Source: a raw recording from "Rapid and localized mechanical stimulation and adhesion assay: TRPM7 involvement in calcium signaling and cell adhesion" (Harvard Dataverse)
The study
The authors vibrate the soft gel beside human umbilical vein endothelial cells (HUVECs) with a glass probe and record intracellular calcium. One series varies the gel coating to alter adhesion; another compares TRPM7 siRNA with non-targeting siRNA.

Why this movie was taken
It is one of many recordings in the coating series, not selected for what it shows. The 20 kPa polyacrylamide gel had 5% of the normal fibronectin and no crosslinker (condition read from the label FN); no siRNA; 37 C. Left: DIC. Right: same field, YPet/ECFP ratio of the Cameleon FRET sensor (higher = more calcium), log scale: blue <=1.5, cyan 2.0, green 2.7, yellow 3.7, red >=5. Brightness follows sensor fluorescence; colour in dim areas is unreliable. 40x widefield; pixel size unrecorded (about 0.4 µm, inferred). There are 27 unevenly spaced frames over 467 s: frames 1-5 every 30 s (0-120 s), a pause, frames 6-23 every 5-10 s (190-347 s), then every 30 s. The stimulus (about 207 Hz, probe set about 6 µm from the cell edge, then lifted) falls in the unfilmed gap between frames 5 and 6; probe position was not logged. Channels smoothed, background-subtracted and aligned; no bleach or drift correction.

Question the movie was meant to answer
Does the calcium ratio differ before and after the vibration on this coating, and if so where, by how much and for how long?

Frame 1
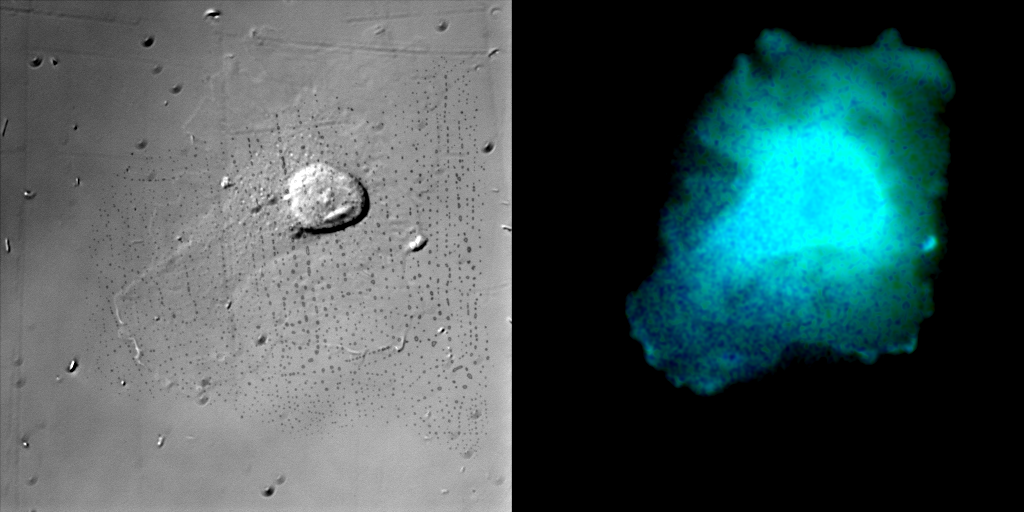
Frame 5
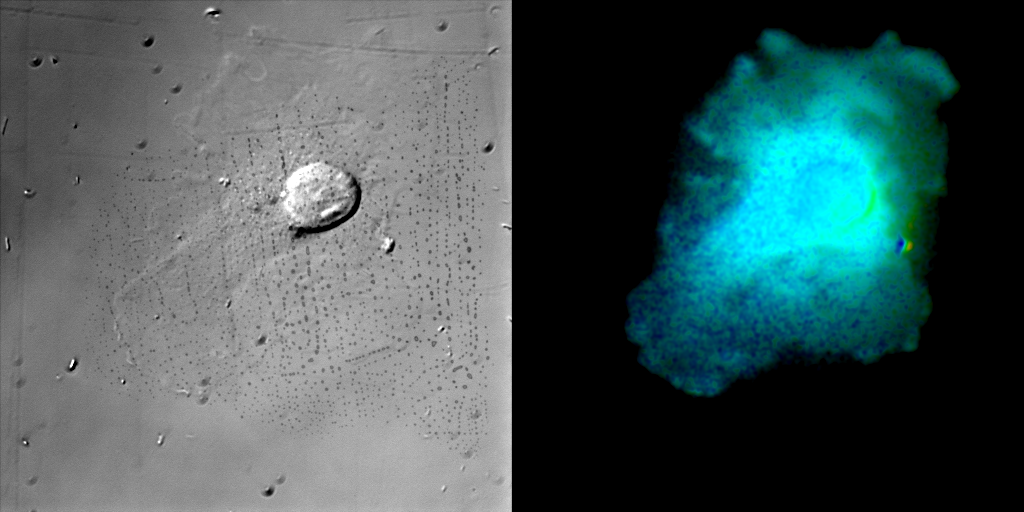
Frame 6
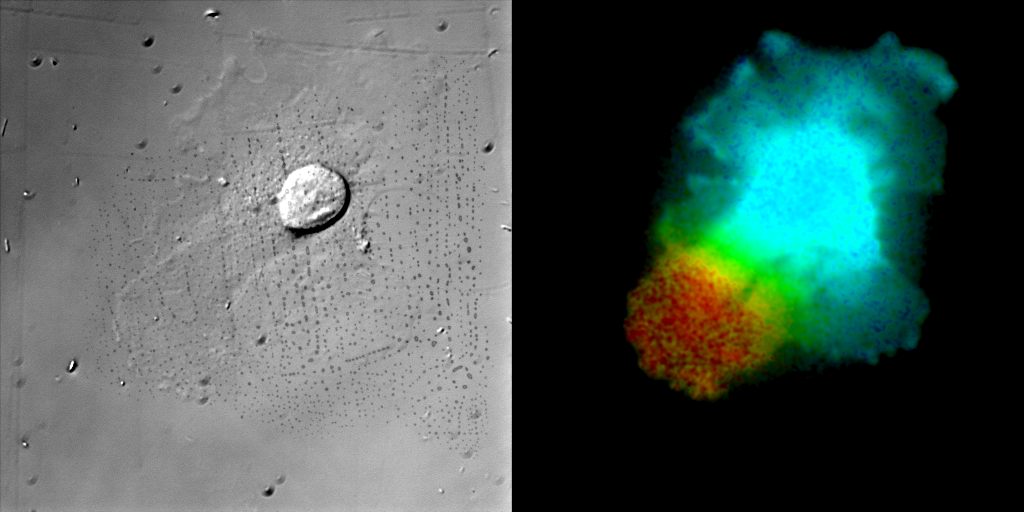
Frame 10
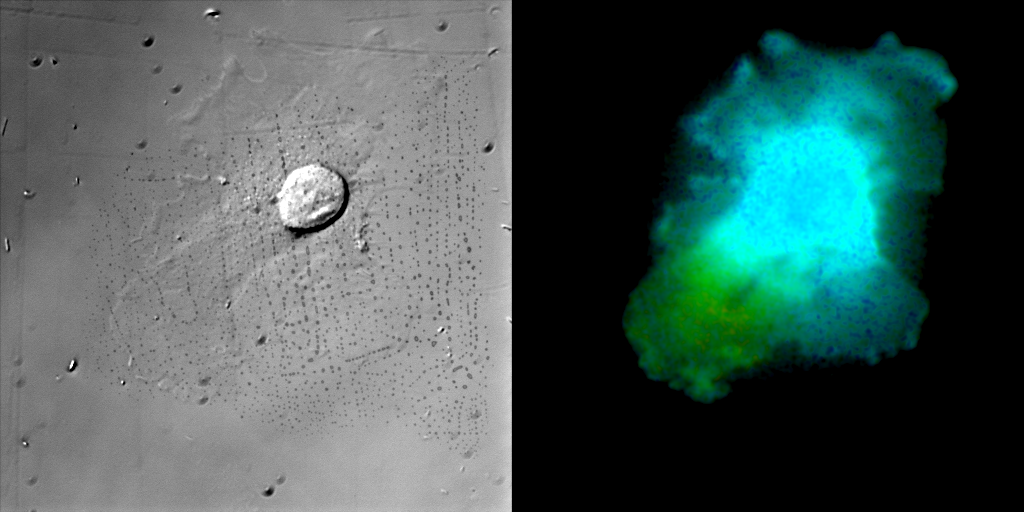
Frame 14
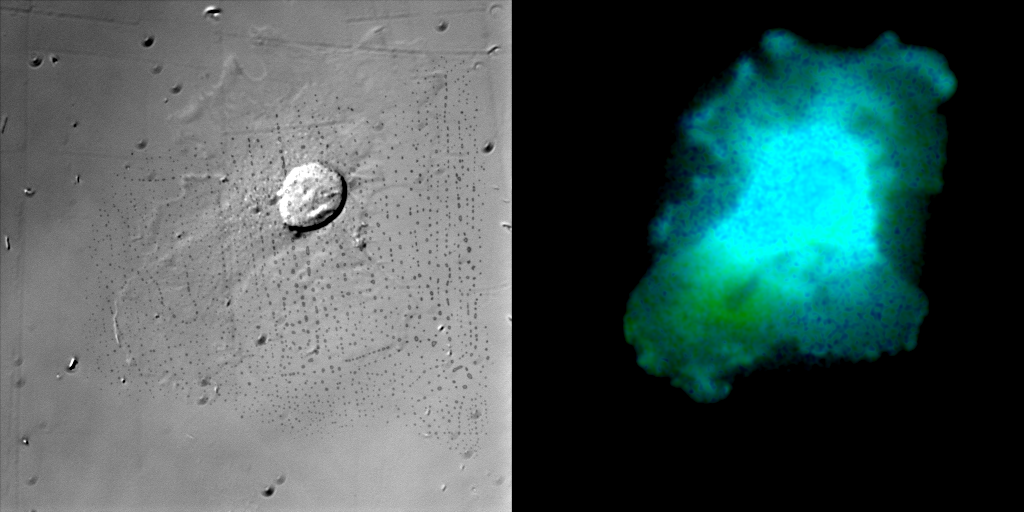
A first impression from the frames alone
The largest movement and the calcium rise occur on opposite sides of the cell. Seen: the flank withdraws, and the knob and nuclear region shift toward the cell centre, before and across the gap, with no lasting calcium rise there. The lobe on the far side rises from about 1.9 to 4.4 with little change of outline. Inference: if the flank was pushed or released, tension could have passed through the cytoskeleton and opened channels at the far lobe. Alternatively, the probe was beside the lobe and the flank retraction was independent. The two readings give opposite accounts of where force becomes calcium, and the unlogged probe position leaves both open.

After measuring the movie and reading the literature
Cell's calcium rose where the probe probably touched
In this one cell, one side was already pulling in before the gel was vibrated, while calcium rose in a different lobe close to where a speck of debris vanished, so the unseen probe probably touched down by that lobe and force need not have crossed the cell.

The first reader saw correctly that this cell moves most on one side and raises calcium on another, about 123 degrees apart. It is one cell and one stimulus, and the deciding record, the probe's position, does not exist. I can only infer it.

The right flank was withdrawing from the first frame. Its knob crept inward 3-4 px per 30 s, jumped 16 px between 90 and 120 s, moved 24 px across the 70 s gap and almost stopped. The nuclear bulge shifted the same way. The retraction therefore began, and was at its fastest on film, before the logged stimulus. Whether vibration added to the last part is untested. Outlines of three of five other cells lost at least 8 px in some step without stimulus, though noise contributes. A flank letting go by itself is the simplest reading; its cause is untested.

Calcium in the lobe did not follow that retraction. It stayed at 1.88-1.90 while the knob moved fastest on film, stood at 4.36 when filming resumed and returned to baseline by 327 s; the nuclear region stayed near 2.0. The brief flank signal in frame 5 fits motion between colour exposures.

A debris particle 50 px outside the lobe was present in all five early frames and absent from all 22 later ones. It was the only one of 98 strong particles lost, against 0 of 94 and 0 of 97 in neighbouring pairs, and its distance fits the tip described in the paper. By chance a single loss would fall in the lobe's direction about 9% of the time. Across six movies the gap removes 15 of 715 stable particles and 12 null pairs remove 0 of 1397. In the three other movies with any rise, 6 of 8 losses lie toward it, against 92 of 372 stable particles. The group's 2011 paper puts the tip below the cell in camera view.

Against this: only one of two other strong responders shows displaced debris; the other lost 0 of 129. Three of four objects in the expected area here stayed. Most lower-side losses come from two cells with weak or no response. The background light changes across the gap, but in a direction that differs between movies, so it locates nothing.

So the lobe probably responded because it was nearest the probe, the source paper's typical result. The first reader's alternative is favoured; force sent across the cell is not needed, though not excluded.

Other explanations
R1. Probe at the right flank, tension carried to the far lobe (about 5%). For: the flank moves most; the probe was not filmed. Against: retraction began before the stimulus; no lasting calcium rise there; the one strong particle lost is beside the lobe. Test needed: probe position or traction; not possible here.

R2. Probe beside the lobe, but flank release changed tension and modified the lobe's response (about 7%). For: overlapping times in one contractile cell. Against: the lobe's ratio did not move while the flank moved fastest on film; 2 other cells gave local responses of 2.27- and 2.37-fold. Test needed: many cells with and without retraction; not possible here.

R3. Lobe rise spontaneous (about 2%). Against: 5 of 5 flat baseline frames, and already decaying when filming resumed. No sham control opened.

R4. Ratio artefact: rejected for the lobe (smooth, decaying, little movement); accepted for the frame-5 flank spot.

R5. Probe approach or vibration added to the last 24 px of retraction. Untested for the gap; it cannot explain the onset. It is compatible with the main explanation.

The remaining roughly 4% is other probe positions.

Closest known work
Nearest, opened: PMC4422584, the source paper. Same assay; local rise near the probe. It does not discuss flank retraction or give per-cell probe positions in the passages read.

PMC3203865, opened by passages: same group, HUVECs on gel with Cameleon, laterally vibrated probe below the cell in camera view; 80% global and 20% local responses, local meaning restricted to areas close to the tip. Differs: horizontal vibration, 13 um gap, crosslinked fibronectin.

PMC6685976, abstract only: traction forces evoke localised Piezo1 flickers without applied force; relevant to R2. PMC8942371, abstract only: cells make protrusion-retraction cycles. Hayakawa 2008, not opened, seen as a citation: stress fibres transmit force to channels; a precedent for R1.

Left as new: only the single-cell co-occurrence of an earlier flank retraction with the local response, plus a debris clue to an unlogged probe position. Neither is a biological finding.

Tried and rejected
Dark dots as gel marks: rejected, fixed to the camera. Residual gel displacement: sub-pixel, up to about 0.75 px, just as large far away (y355 x450) and confounded by fixed dots. Background light as a probe locator: rejected in a check, since its direction varies between movies; I had also read the colour map of a check with the wrong sign, and below the lobe is relatively darker. Edge loss of 8-10 px in '4 of 5' movies was a miscount; it is 3 of 5. Automatic nuclear segmentation merged with texture, replaced by template tracking. A lower particle threshold gave 4 of 145 changed in the main gap: the vanished particle, a thin streak beside it, one at left, and one at upper right (36,417) on a moving edge that also failed between frames 1 and 5; it also gave many null losses in a noisy movie.

Display: the analysed file is smoothed, background-subtracted and colour-coded, and the unfilmed 70 s gap hides motion and calcium onset. These could create the frame-5 spot and blur gradients; they would not create a decaying 2.3-fold lobe rise or a 50 px DIC knob movement. No averaging or projection is involved.

